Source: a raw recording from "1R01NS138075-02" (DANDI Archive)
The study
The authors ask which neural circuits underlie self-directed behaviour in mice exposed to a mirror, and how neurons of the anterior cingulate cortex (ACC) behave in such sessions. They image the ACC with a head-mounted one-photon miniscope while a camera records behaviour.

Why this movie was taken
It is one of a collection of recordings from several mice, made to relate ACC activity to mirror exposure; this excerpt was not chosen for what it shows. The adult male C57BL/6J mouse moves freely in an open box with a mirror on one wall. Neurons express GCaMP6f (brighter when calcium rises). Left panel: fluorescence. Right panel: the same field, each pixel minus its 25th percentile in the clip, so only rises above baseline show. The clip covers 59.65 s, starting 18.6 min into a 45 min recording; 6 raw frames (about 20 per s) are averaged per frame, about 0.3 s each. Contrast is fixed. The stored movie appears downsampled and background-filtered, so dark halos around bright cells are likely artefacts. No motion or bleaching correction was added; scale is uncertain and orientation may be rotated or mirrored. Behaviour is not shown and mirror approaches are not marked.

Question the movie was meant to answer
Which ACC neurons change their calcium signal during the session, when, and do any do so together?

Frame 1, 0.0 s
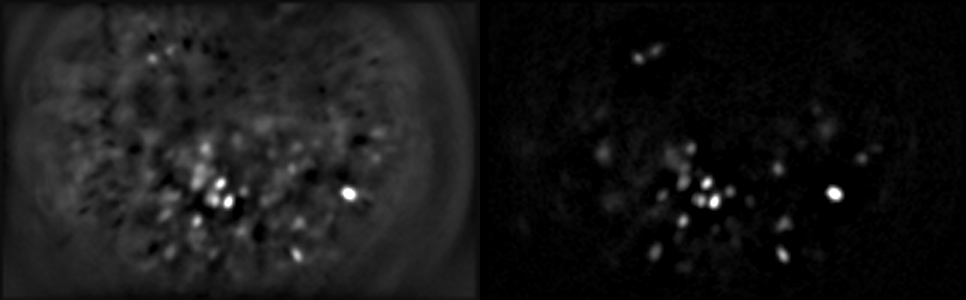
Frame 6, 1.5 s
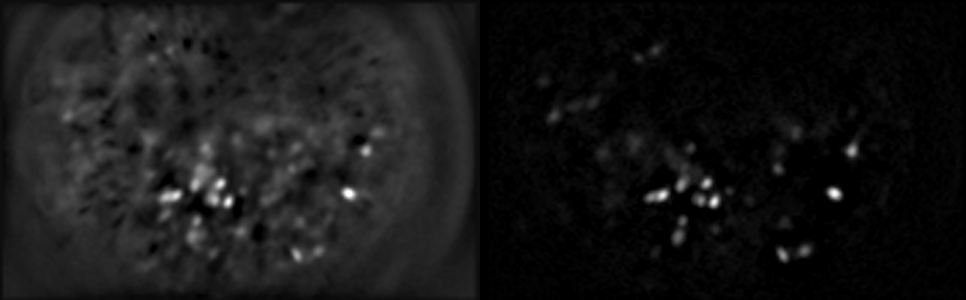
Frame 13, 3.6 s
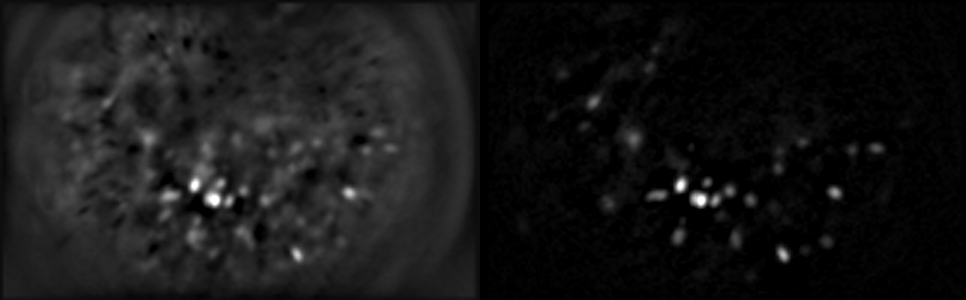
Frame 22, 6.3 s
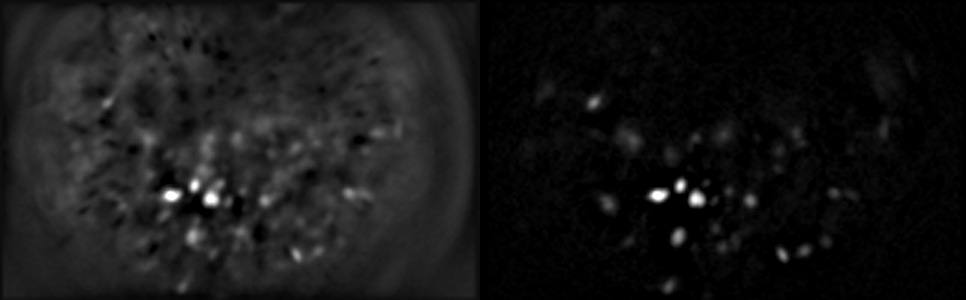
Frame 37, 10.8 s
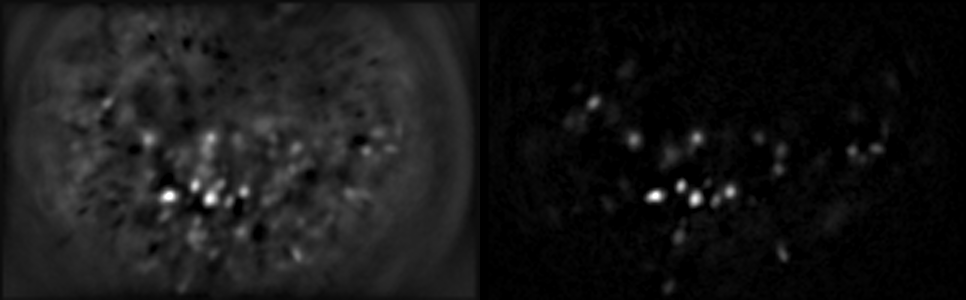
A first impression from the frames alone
Two separated neurons appear active together in four episodes. Seen: these two positions are both bright at 0 s and largely weak through 3-10 s. They are bright together at 11.7-16.8 s, again at 23.7-28.8 s, and again at 37.5-39.6 s. In the second and third episodes they fade over a similar period. A third central neuron above them joins at 0 s and 11.7-16.8 s but hardly at 23.7 s. The notes treat each episode separately and conclude that no fixed ensemble is shown. Inference: a small loosely bound subset with shared input or mutual connections. Caution: the lower cell is also active without its partner at 45.9-49.2 s, peaks within episodes differ, and the pair was picked after looking at many cells, so chance remains possible.

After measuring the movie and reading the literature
Two nearby brain cells repeatedly light up together
In a freely moving mouse, two separate nerve cells brightened within two seconds of each other three times in a minute, but the first cell also brightened twice without the second, and one minute is too short to tell a real partnership from a lucky match among 83 active sources.

The decisive tests, coincidence over the full 45 minutes and alignment to mirror approaches, could not be run: only one minute without behaviour is available. What follows is therefore about one pair in one mouse.

Neurons recruited by the same event should brighten together, repeatedly. The traces confirm what the first reader saw. Cells A and B lie 12.2 pixels apart, about three cell widths, and begin to rise together near 10.5, 23 and 36 s. At 0 s both are already fading, so the fourth episode is only a tail. All 3 of B's filmed onsets are shared, but just 3 of A's 5: A rises again at 25 s, and at 45 s with no response in B. Cell C joins the 0 s tail and the 10.5 s event only.

These are two cells and not one spread by the optics. The tissue between them stays dark; 10 of 11 other points equally far from B do not copy it, and the exception lies on an active neighbour; the correlation survives demixing (0.75). The image moves at most a tenth of a pixel. Frame averaging and baseline subtraction could not create the onsets. Peaks clip at the display limit, so peak order is not used. Excerpting is the real weakness: a minute can make a chance run look like a habit.

Do they belong together? Against it: although p=0.021 alone, 58% of shuffled fields hold a nearby pair as tight, and no pair survives correction (lowest q 0.24). The tie is 0.99 in the first 22 s but 0.31, p=0.10, after 30 s. For it: no other source starts in all three shared windows, and the field contains more tight pairs than shuffles do, 25 against 9.8 overall and 4 against 0.88 among neighbours. Some of that excess may be shared slow change in activity. B leads by 0.4, 0.6 and 1.8 s, too long and variable to suggest direct connection.

Among other mice the excess of equally tight pairs appears in 1 of 3 movies, and the excess at a looser threshold in 2 of 3.

The nearest paper I opened, PMC8118626, shows prefrontal groups coactive above shuffled data in a behaviour-specific way; nothing beyond this individual pair is new. The record has no pair analysis and no source paper was found.

I conclude that the co-brightening is real, and that shared drive (about 50%) and selected coincidence (about 43%) are not separable here. The cause and any link to the mirror are untested.

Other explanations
(1) Coincidence picked out after looking at many cells, about 43%. For and against as above; 24 of 3,403 pairs are at least as tight, and about 10 are expected by shift alone. 
(2) Direct or mutual connection, about 4%. Against: B's lead varies from 0.4 to 1.8 s, A rises twice without B. 0.3 s frames cannot resolve synaptic timing. 
(3) Optical leak, halo or one cell counted twice, about 2%. Against: dark gap, 10 of 11 ring points, B flat during A's 45 s event, correlation kept after demixing. 
(4) Movement, illumination, averaging or excerpting artefact, about 1%. Shift at most 0.1 px and field median within 1 raw unit. Averaging six frames and the 25th-percentile subtraction cannot make separate cells rise: the traces come from the left panel, without that subtraction. Background filtering could distort neighbours but not produce positive shared onsets. Display clipping flattens peaks and could raise the 0-22 s correlation, not create onsets. Excerpting matters most: 60 s of a 45 min recording can make a chance run look like a habit.

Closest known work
Nearest: PMC8118626 (opened, checks, passages only): microendoscope GCaMP imaging of mouse prefrontal cortex; neuron combinations coactive above swap-shuffled data in a behaviour-specific way. Same: method, frontal cortex, freely behaving mice, small coactive groups, members leaving one triplet for another between contexts. Differs: social versus home-cage behaviour, long recordings, population statistics. Left as new: only this individual pair, with no demonstrated significance. 
PMC8376248 (opened, a check, passages): coactive pairs in mouse visual cortex defined by circular-shift surrogates, stable and transient ensembles. Same: test type. Differs: two-photon, visual cortex. 
PMC10942583 (opened, a check, passages): miniscope imaging of ACC with cerebellar recordings; correlations attributed largely to social behaviour, not intrinsic connectivity. Same: region, technique. Differs: cerebellum-to-ACC pairs. 
PMC9259602 (not opened, abstract only): mPFC coactivity patterns and social preference.

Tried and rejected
Needed but could not be run: the full 45 min coincidence test and alignment to mirror approaches (only 60 s and no behaviour supplied). 
Run and against a specific pairing: selection-aware shuffle (58%, q 0.24), late-clip test (r=0.31, p=0.10), tighter coincidence windows. Fully shared near pairs: 1 vs 0.56 expected, p=0.42. 
Run and against pure chance: excess of tight pairs; this made me withdraw an earlier statement that chance suffices. 
Rejected: leak, motion and brightness. Population-mean drive across the clip: correlation about 0, though 13 sources start at 9.6-11.9 s vs 7.4 expected and 10 vs 7.4 at 21.9-24.2 s (5 vs 9.1 at 35-38 s). 
Positive control: a weakened, noisy copy of each cell delayed one frame gave median r 0.86, per-pair p 0, so the per-pair test is sensitive; but a 200-frame clip can hardly pass correction for 3,403 pairs, so non-significance is not independence. 
Single-pair shift p values of 0 were not relied on: slow traces give few independent shifts. Extraction is a simple local factorisation, not CNMF-E; some of the 83 sources may be processes or split cells.

